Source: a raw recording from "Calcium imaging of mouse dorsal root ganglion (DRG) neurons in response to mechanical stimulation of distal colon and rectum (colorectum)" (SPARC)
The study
The authors image DRGs still connected to the colorectum ex vivo, apply distension, mucosal shear and then chemicals to the gut, and ask which sensory neurons respond and where they lie.

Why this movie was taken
It is one of many recordings surveying ganglia across spinal levels, not chosen for what it shows. It films the T12 DRG of a female mouse (16.7 weeks, saline group). VGLUT2 sensory neurons express GCaMP6f (brighter when calcium rises); widefield. The file name indicates mucosal shear (fluid flow along the lining; 20-30 ml/min in the record); onset times are not recorded. Only a small share of a ganglion's neurons serve the colon. Top: fluorescence as deposited, reduced in size. Bottom: the same field aligned, each spot's rise over baseline relative to its surroundings (black none, white 6%), lightly smoothed; it hides field-wide changes, and focus shifts, movement or debris can light it up; rings or crescents are probably dust. 175 frames, 0 to 34.8 s, one kept in 12, so brief events can be missed. Scale not recorded; the record's pixel size and frame rate do not fit this file.

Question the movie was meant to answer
Do any neurons in this ganglion change calcium during the recording, and if so which, when and how?

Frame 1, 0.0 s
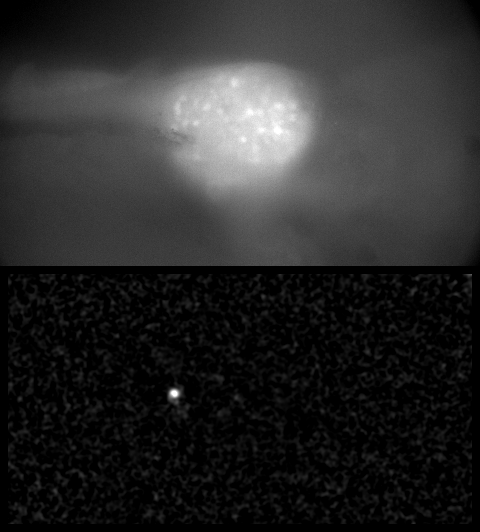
This is a T12 dorsal root ganglion, a cluster of sensory cell bodies whose axons run one way to the body, including the colorectum, and the other way to the spinal cord. The ganglion is the bright oval; a paler nerve or root trunk joins one end and another strand probably leaves below. When fluid shears the colonic lining, a mechanosensitive ending can depolarise and fire. If those spikes invade the soma, voltage-gated channels admit calcium, and GCaMP6f in VGLUT2 neurons brightens within a fraction of a second, then fades over about a second or longer as calcium is cleared. Shear probes which few neurons carry that message.

Dozens of somata stand out against out-of-focus glow, but their resting brightness reflects reporter level and depth as well as calcium, so it does not identify active cells. Relative to baseline, nearly the whole ganglion is quiet. One compact, soma-like spot is already elevated, at the ganglion's margin beside the trunk. It may be a neuron with raised calcium, from spontaneous firing or earlier input, since shear onset is unknown. Dark debris lies close by, however, so movement could produce the same signal. A rapid rise and smooth decay at a fixed place would favour a neuron.

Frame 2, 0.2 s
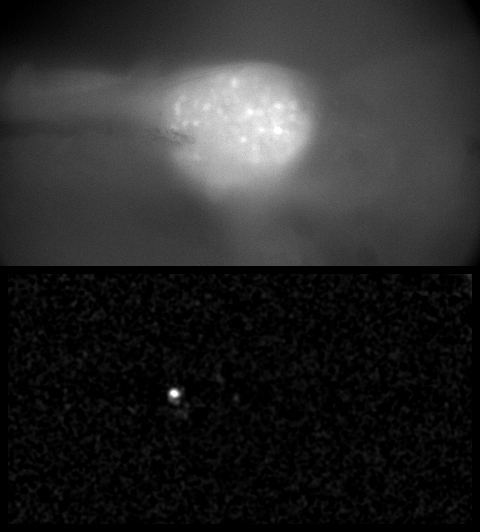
The candidate neuron beside the trunk stays elevated while the rest of the ganglion remains quiet, so no second cell has clearly been recruited over these 0.2 s. Its signal holds the same place and compact, soma-like shape. That fits a cell body whose calcium is still high, but 0.2 s is short compared with the usual clearance of somatic calcium, so even a cell that had stopped firing could look this way. The core is at or near the top of the display range, which could hide a modest rise or fall.

A weak fringe persists on the side toward the dark debris. It could be scattered light from the soma or a slight displacement of the debris, so the movement explanation remains open. If this is a neuron, its activity began before the recording did, and nothing yet ties it to shear. The faint flickers elsewhere are no stronger than background noise.

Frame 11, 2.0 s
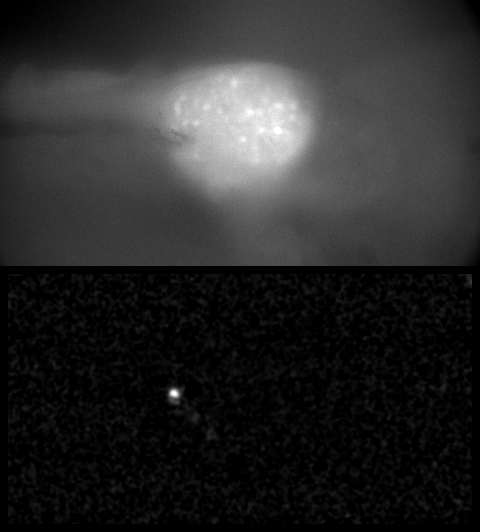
The candidate neuron beside the trunk shows no discrete calcium transient over nearly two seconds: its signal stays high, fixed and compact, while its saturated core shrinks slightly and its fluorescence eases by about 1%. A soma that had fired one brief burst should probably have dimmed more by now, so a real neuron would need to be still firing at a low rate or clearing calcium unusually slowly. The dark debris at its edge has neither moved nor changed sharpness, so a fresh displacement of debris does not explain the signal.

Two further patches have appeared. One lies just across the debris, traceable from about 1.2 s, and the other farther into the ganglion's dimmer part, just emerging at 2.0 s. Each brightens in its own place rather than sliding from one to the other, and the lag of nearly a second is far too slow for a spike travelling along an axon. They could be two deep, out-of-focus somata beginning to load calcium independently. At 1% or less each needs to persist, and no shear response is evident yet.

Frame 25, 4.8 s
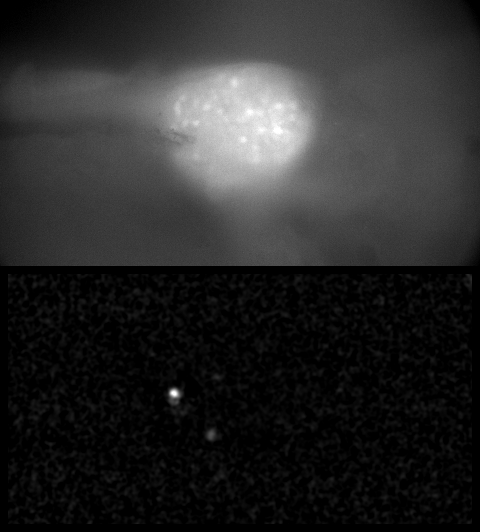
A second cell body may be accumulating calcium: the farther of the two faint patches strengthens between about 2 and 4 s, then holds at roughly 2% above baseline, compact and fixed in the ganglion's dimmer part. The nearer patch, just across the debris, peaks at about 3 s and fades by 4 s without travelling onward, so the two behave as separate sites.

A single burst should make GCaMP6f jump and decay. A slow climb to a plateau would suit repeated low-rate firing, with each spike adding calcium before the last is cleared. No distinct soma is resolved at the farther patch in the fluorescence, so a neuron would probably lie deep or out of focus. In a recording of this ganglion at another focal level, the same spot brightens more strongly, which supports a deep cell. Without a shear onset, this cannot be called a shear response.

The candidate beside the trunk stays elevated, though its fluorescence has eased by about 2% since the start while the debris beside it has not moved. That suits a soma unloading calcium very slowly better than displaced debris.

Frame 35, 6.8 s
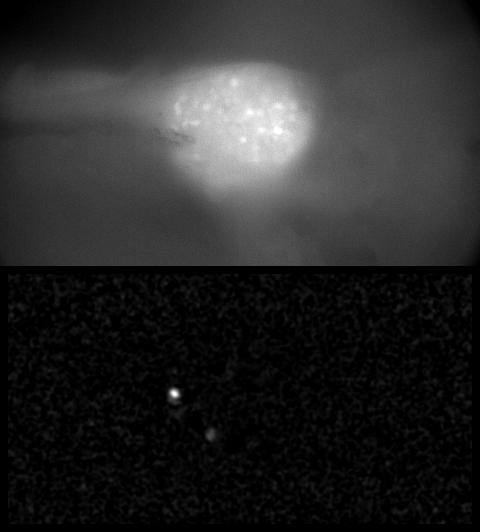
A third cell starts to load calcium during these two seconds. It sits just inside the ganglion from the trunk-side candidate, in the gap between two resolved somata, and its fluorescence begins to creep up at about 4.8 s and keeps rising to 6.8 s. Only a trace shows against baseline from 6.4 s, so the early climb is easily missed. The somata on either side keep their brightness and place, so a shift of one of them is not the cause. A rise this slow suits spikes arriving at a low rate, each adding a little calcium, or another slow calcium source.

The possible second neuron, in the ganglion's dimmer part, neither climbs further nor clearly decays: it wavers near 2% above baseline. If it is a soma, calcium entry must roughly balance pumping and buffering, probably through steady low-rate firing, and single-spike ripple could be lost at this sampling.

The trunk-side candidate is almost unchanged. The other resolved somata remain at baseline, so shear, if it is flowing by now, has not visibly recruited them.

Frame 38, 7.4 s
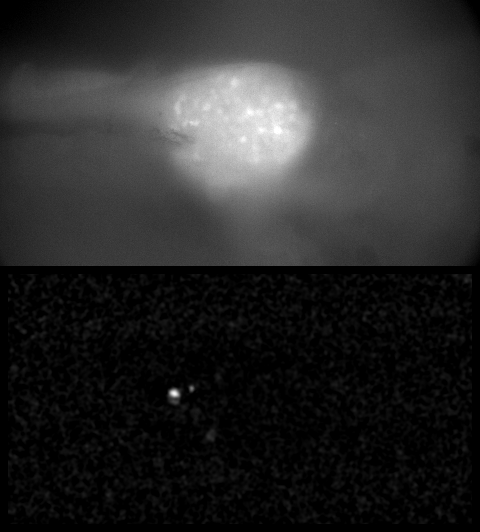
The third cell's calcium rise now accelerates, among the resolved somata just inside the ganglion from the trunk-side candidate. After a slow creep since about 4.8 s, it strengthens between 7.0 and 7.4 s to about 2–3% above baseline without changing place. If spikes drive it, they are now opening calcium channels in the soma faster than calcium is cleared, and a climb spread over many frames fits a train with rising rate better than a single spike.

Some neighbouring signals change at the same time. The possible second neuron dips from its plateau, the trunk-side candidate's core falls out of saturation, and a faint patch appears deeper in the ganglion. A shared tissue shift is unlikely to explain this: the debris and the ganglion stay put, and the two somata flanking the new cell do not change. The trunk-side candidate's fringe simply keeps its proportion to the core, as scattered light would. The dip in the second neuron is brief, so it cannot yet be read as calcium clearance.

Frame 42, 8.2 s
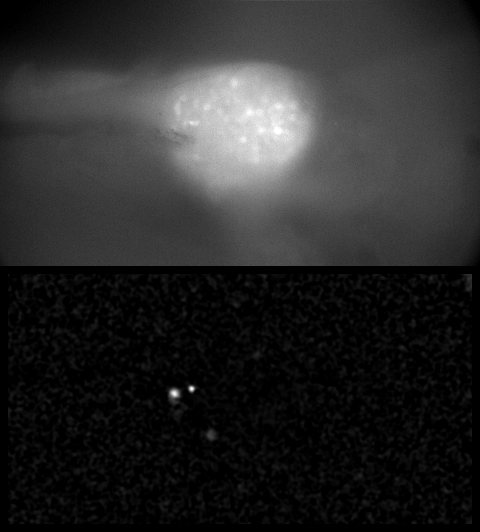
The third spot behaves like a neuron loading with calcium. Among the resolved somata just inside the ganglion, it climbs steadily in place from 2–3% at 7.4 s to near the top of the display range (6%) by 8.2 s, becoming rounder and more compact. Counting the slow creep in its fluorescence from about 4.8 s, the rise has lasted over three seconds. GCaMP6f would reach its peak much sooner after a single spike, so a sustained train, with calcium entering faster than it is pumped out, is more likely.

The fluorescence now shows a distinct bright body filling the gap between two somata that themselves stay in place, so this is a cell brightening rather than a bright neighbour sliding.

The others follow their own courses: the possible second neuron regains its earlier plateau by about 7.8 s and then eases, the deeper faint patch fades, and the trunk-side candidate stays slightly below its starting level. Decay has yet to be seen, and neither shear timing nor a colonic target is established for this cell.

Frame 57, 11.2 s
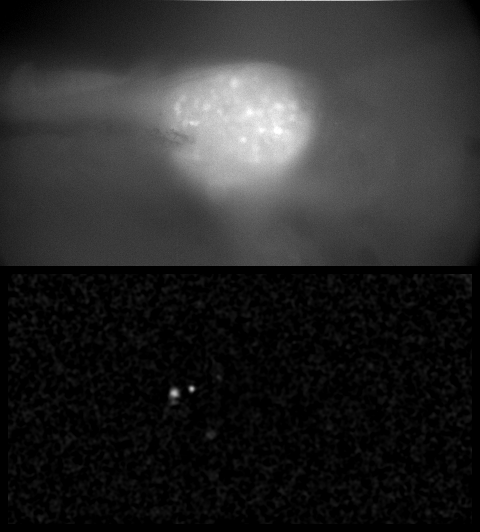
The third spot has stopped gaining calcium and is probably starting to clear it. It holds near the top of the display range until about 10.2 s, then dims in place to roughly three-quarters of that range by 11.2 s. A rise of more than three seconds, a plateau of about two and then a decline fits a neuron whose spike train slows or stops, so pumps and mitochondria remove calcium faster than it enters.

The trunk-side candidate's slow decline also steepens, from about 9.4 s. It has been easing since the start, and its fringe dims in proportion, as one fading soma partly hidden by debris would. The ganglion and debris have not shifted, so the two neighbours are more likely clearing calcium separately than going out of focus together.

The possible second neuron dips at 9.6 s, partly recovers, then weakens, which could be intermittent low-rate firing near the detection limit. One resolved soma farther in shows a faint trace between about 10.4 and 11.6 s, barely above background and too weak to count as recruitment.

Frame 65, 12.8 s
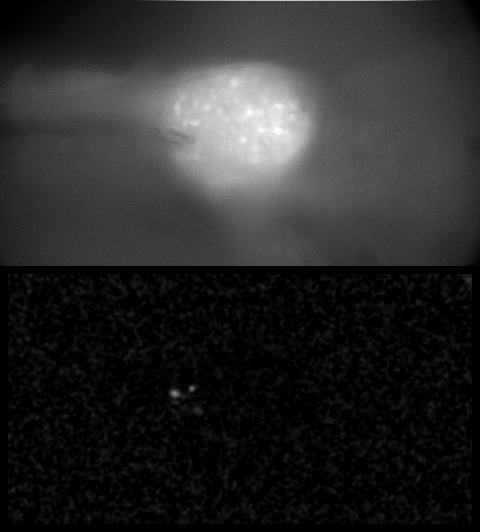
The third spot keeps losing calcium in place, from about three-quarters of the display range to roughly half by 12.8 s. The fluorescence itself shows a gentler fall, with about 60% of the rise still present, because the display's baseline sits above this cell's early resting level. If it is a neuron, removal now exceeds entry, but the decline is much slower than GCaMP6f's own decay, so firing is probably tapering off or clearance is slow in this soma.

It is not fading alone. The trunk-side candidate dims over the same interval and spreads slightly sideways, and the possible second neuron sinks close to background by 12.6 s. With no measurable change in tissue position or in the sharpness of the somata, these are better read as cells that happen to be unloading together than as focus drift. A faint, separate patch appears at the debris tip by 12.2 s; whether it is another cell is unclear.

The faint trace at the soma farther in is gone by 11.8 s, so that cell was not convincingly recruited.

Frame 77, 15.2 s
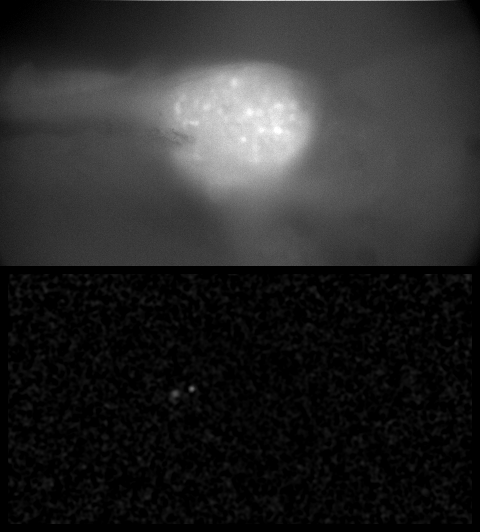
The third spot has stopped clearing calcium and may be getting fresh input. It dips below half the display range by about 14.0 s, brightens modestly in place by 14.8 s, then eases back by 15.2 s. If this is a neuron, an interrupted decline fits a few renewed spikes whose calcium entry briefly outpaces removal, and the same small bump is present in the fluorescence.

The trunk-side candidate instead keeps fading, to roughly a third of the range, and becomes diffuse with a weak tail along one side. As a dim soma sinks toward the surrounding glow its outline becomes harder to resolve, and the debris beside it has not moved. The two neighbours now follow different courses, as separately driven cells would.

The faint patch at the debris tip disappears by 14.0 s. The possible second neuron regains about 1% in exactly its earlier place between about 14.0 and 15.0 s, then fades, so it may have received brief renewed input. No other resolved soma is recruited.

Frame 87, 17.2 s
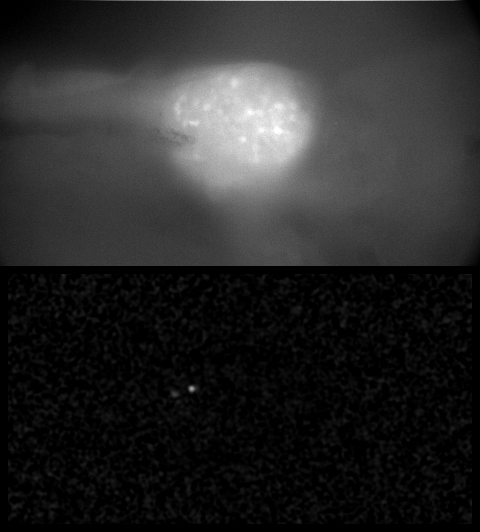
The third spot loses more signal and then regains it, as a soma would if a pause in firing were followed by a new burst. It dims to roughly a third of the display range by 15.8 s, recovers slightly by 16.4 s, then from about 16.8 s climbs in place to around 60% by 17.2 s. The climb spans several frames rather than one jump, so calcium is probably being added by a train rather than by one spike, and it exceeds the small rebound near 14.8 s.

The trunk-side candidate does the reverse: it brightens while the third spot is dimmest, peaks near 40% of the range at about 16.0–16.2 s, then fades to its weakest level so far. Sensory somata do not normally drive each other through direct synapses, but they need not be linked to show this: two cells firing on their own schedules will sometimes swing in opposite directions. Rocking of the tissue is not supported, since neither the debris nor the surrounding somata move. The possible second neuron stays near background, and no other soma is recruited.

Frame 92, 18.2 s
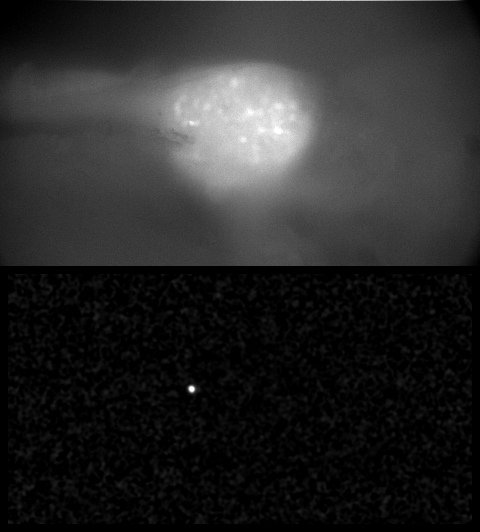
The third spot is loading calcium again, in a second and stronger episode than the one that peaked around 8–10 s. It climbs steadily in the same round, fixed outline from about 60% of the display range at 17.2 s until its core saturates by 18.0–18.2 s. In the fluorescence it already outshines its earlier peak and is now brighter than either flanking soma, so no slide of a neighbour could produce it. If it is firing, this second-long ramp suggests spikes arriving faster than calcium can be removed, rather than one isolated spike.

The trunk-side candidate fades into background by 18.0 s while its neighbour climbs, completing a decline that began at the start. Tissue and debris stay in place, so this looks like a soma returning to rest on its own course. No other resolved soma joins in, which argues against ganglion-wide excitation but does not establish a shear response.

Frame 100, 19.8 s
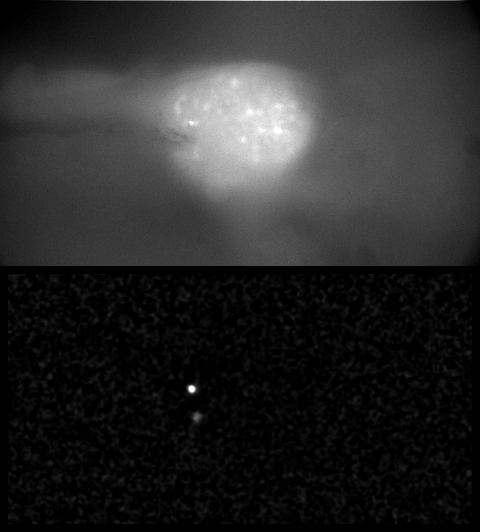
The third spot, just inside the ganglion from the trunk, stays heavily loaded with calcium, and its bright cell body stands out clearly in the fluorescence. Its core has been saturated in the baseline-relative view for nearly two seconds, but the fluorescence shows the rise slowing and levelling off by 19.8 s, at about 1.6 times the first episode's height. A single spike's calcium would be fading by now, so firing probably continues, with entry approaching balance with removal.

A second signal emerges just across the debris. It lies nearer the debris than the possible second neuron, at the place of the nearer patch that was briefly raised between about 1 and 4 s. It is absent at 18.4 s, faint at 18.8 s, and grows in place to roughly 2–3% by 19.6–19.8 s. Repeated rises at one fixed place suggest a deep soma firing again, with scattered light making it look broad and soft.

The trunk-side candidate stays at background, and no other resolved soma joins in, so activity remains sparse and cannot be tied to shear.

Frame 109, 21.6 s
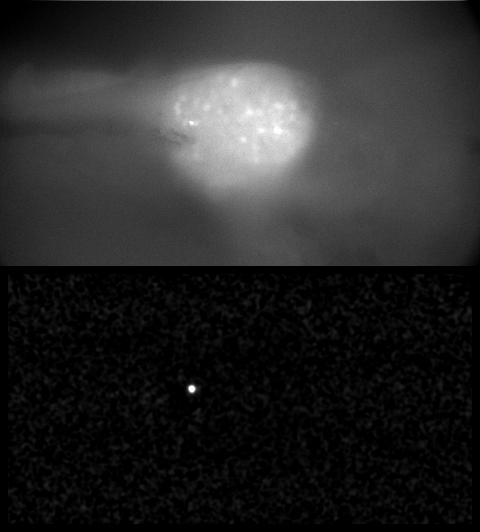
The third spot's soma, just inside the ganglion from the trunk, keeps its calcium high for a further two seconds while staying round and fixed. Its fluorescence peaks at about 20.2 s and then holds almost level, so continued firing probably supplies calcium about as fast as pumps remove it, and this episode already outlasts the roughly two-second plateau near 8–10 s. A faint shoulder on its inner side has followed the cell's own rise since about 18 s. It falls on the neighbouring soma, but it is most simply this cell's scattered light.

The signal across the debris does not last: it holds until 20.4 s, weakens by 20.8 s and is nearly gone by 21.0 s. A rise spread over more than a second followed by a fall within a second could be a short train that stops abruptly; it is not the shape of a single-spike transient. The third spot does not change with it, and nothing moves, so the two are separate events. No other soma joins.

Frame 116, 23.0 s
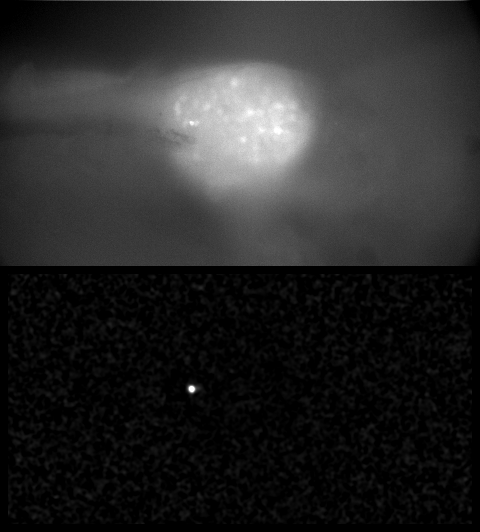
The third spot's soma, just inside the ganglion from the trunk, still holds its calcium high, with the core saturated for about five seconds and no change in place or outline. Its fluorescence has slipped only about 1% since the peak near 20 s. Ongoing firing is the likeliest source, because GCaMP6f would have dimmed well before now after a single burst. A lasting focus shift would also give a plateau, but the somata around it keep their sharpness.

The faint shoulder on its inner side persists at about 1% without a clear trend. It lies where a second small bright body sits against this soma, yet it has followed the active cell's brightness, so scattered light remains the simplest reading and a weakly active neighbour is not established.

Across the debris, a weak signal returns at 22.2–22.6 s in the same place as before and is lost by about 23 s, too faint and brief to count firmly as firing. The other resolved somata stay at baseline.

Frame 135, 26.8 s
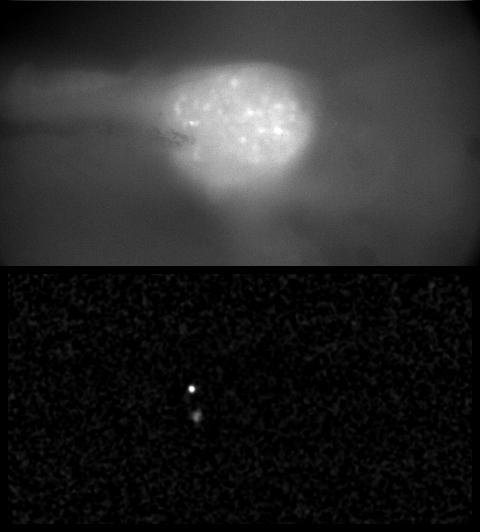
The third spot's soma, just inside the ganglion from the trunk, begins to lose calcium. Its core is still saturated in the baseline-relative view after nearly nine seconds, but the fluorescence has been slipping since about 24 s and falls faster from about 26.4 s, and the saturated area shrinks. Firing is probably slowing, so pumps now remove slightly more calcium than enters. The shoulder on its inner side weakens with it, as this cell's scattered light would.

As this happens, a signal returns just across the debris, in the place that was raised near 20 s. It is barely visible at 26.2 s and reaches roughly 2–3% by 26.8 s, broad and uneven. Repeated rises at one fixed site fit intermittent firing in a deep soma. The debris keeps its position and contrast and the other somata keep their sharpness, so a focus shift is not supported as a common cause of this rise and the neighbour's dimming. No other resolved soma joins.

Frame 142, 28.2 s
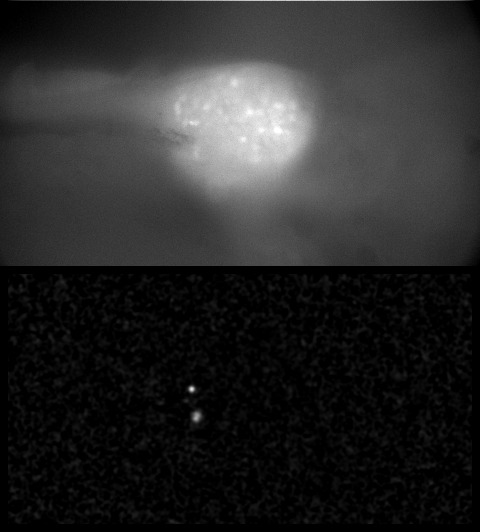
The third spot's soma, just inside the ganglion from the trunk, is clearing calcium as its firing slows. Its core drops out of saturation between about 27.6 and 28.0 s and dims in place, to a little below the top of the display range by 28.2 s. This continues the decline already visible in the fluorescence at 26.8 s; about half of the second episode's rise is still present.

Meanwhile the signal just across the debris climbs steadily from 2–3% to roughly 4%, its strongest so far, and becomes more compact. Growth in place over more than a second could be spikes loading a deep soma. It looks two-lobed, so it may be two close cells or one irregular cell. The two sites trend in opposite directions, but tilting or refocusing does not explain it: the debris between them neither moves nor changes contrast, and the flanking somata stay as they were. Separate cells on separate schedules are more likely. The other resolved somata remain at baseline.

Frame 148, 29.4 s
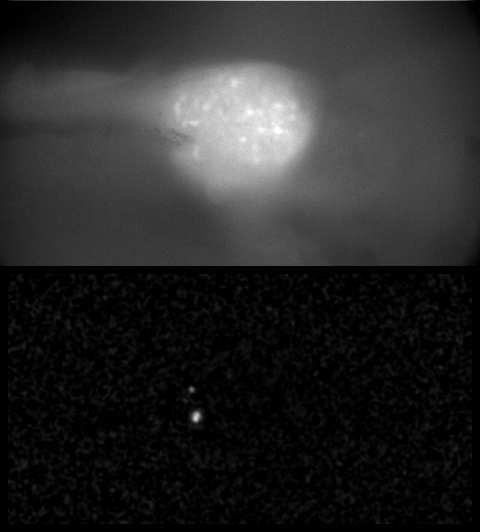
The third spot's soma, just inside the ganglion from the trunk, is clearing calcium smoothly, as a neuron would once its firing stops or slows sharply. It dims in place without changing outline, from just below the top of the display range to roughly half of that by 29.4 s. In the fluorescence it loses about a third of its remaining rise in 1.2 s, which means halving in about two seconds. That is faster than its decline after the first episode, yet slower than single-spike decays in sensory neurons even with the slower GCaMP6s, whose time constant is about 0.7 s (PMC5898788). Some firing may therefore be tailing off, or a heavy calcium load may be slowing removal.

Across the debris, the two-lobed signal gains until about 28.8 s, reaching roughly 5%, then holds while its neighbour keeps fading. If it is a soma or a touching pair, entry now about balances removal. The differing time courses and the unmoved debris favour separate cells over a tilt. No other resolved soma joins.

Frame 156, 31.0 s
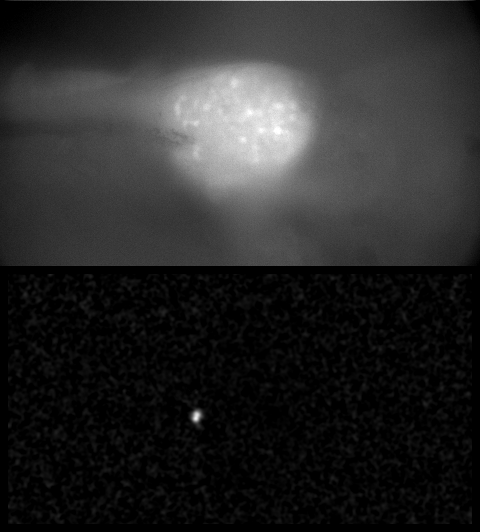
The third spot's soma, just inside the ganglion from the trunk, has almost returned to rest. Its signal falls in place to a faint trace by 30.4 s and is lost in background by 30.8 s, although the fluorescence there still keeps about 15% of the second episode's rise at 31.0 s. A smooth fall over several seconds fits pumps and mitochondria clearing calcium after firing stops, and the two flanking somata are again separated by a dark gap.

Across the debris, the two-lobed site stays loaded and strengthens slightly, its core nearing the top of the range. Sustained firing could supply this calcium. Two small bright bodies, almost touching, are now visible at its place in the fluorescence, so the lobes could be two adjacent cells, though one irregular soma is possible. A weak tail on the outer side is too faint to interpret. The debris and the surrounding somata hold their position and sharpness, so refocusing is not a good explanation for one site fading as the other brightens. No other soma joins.

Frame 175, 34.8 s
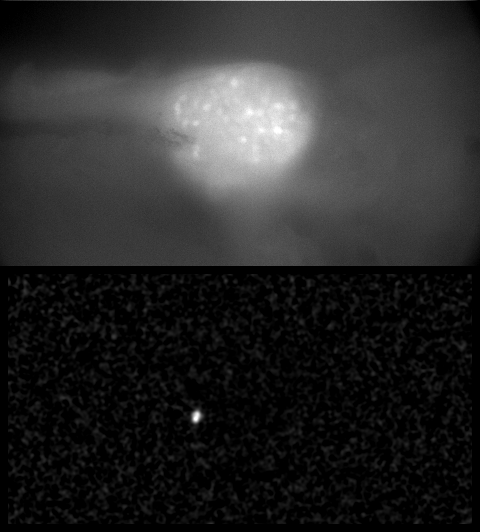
The two-lobed site across the debris stays loaded with calcium to the end of the recording. Its signal strengthens a little, its core reaching the top of the display range by about 33 s, then holds in place with its lobes more fully merged. If it is one soma or a touching pair, sustained firing probably balances calcium removal; the fluorescence flattens too. The third spot loses the last of its calcium by about 33 s and stays at rest, so its neighbour's plateau is independent of it. A faint streak runs toward the debris between about 31.6 and 34.2 s, but the debris and the somata are no sharper or displaced than before.

Overall, the third spot is the best candidate for a neuron, with two slow rises and a smooth final recovery. The site across the debris, raised three times in one place, is nearly as good but its recovery was not filmed. The trunk-side candidate was probably a soma unloading calcium that had entered earlier, and the possible second neuron a weak, deep one. Most resolved somata stayed quiet, and neither shear responsiveness nor a colonic target is established.

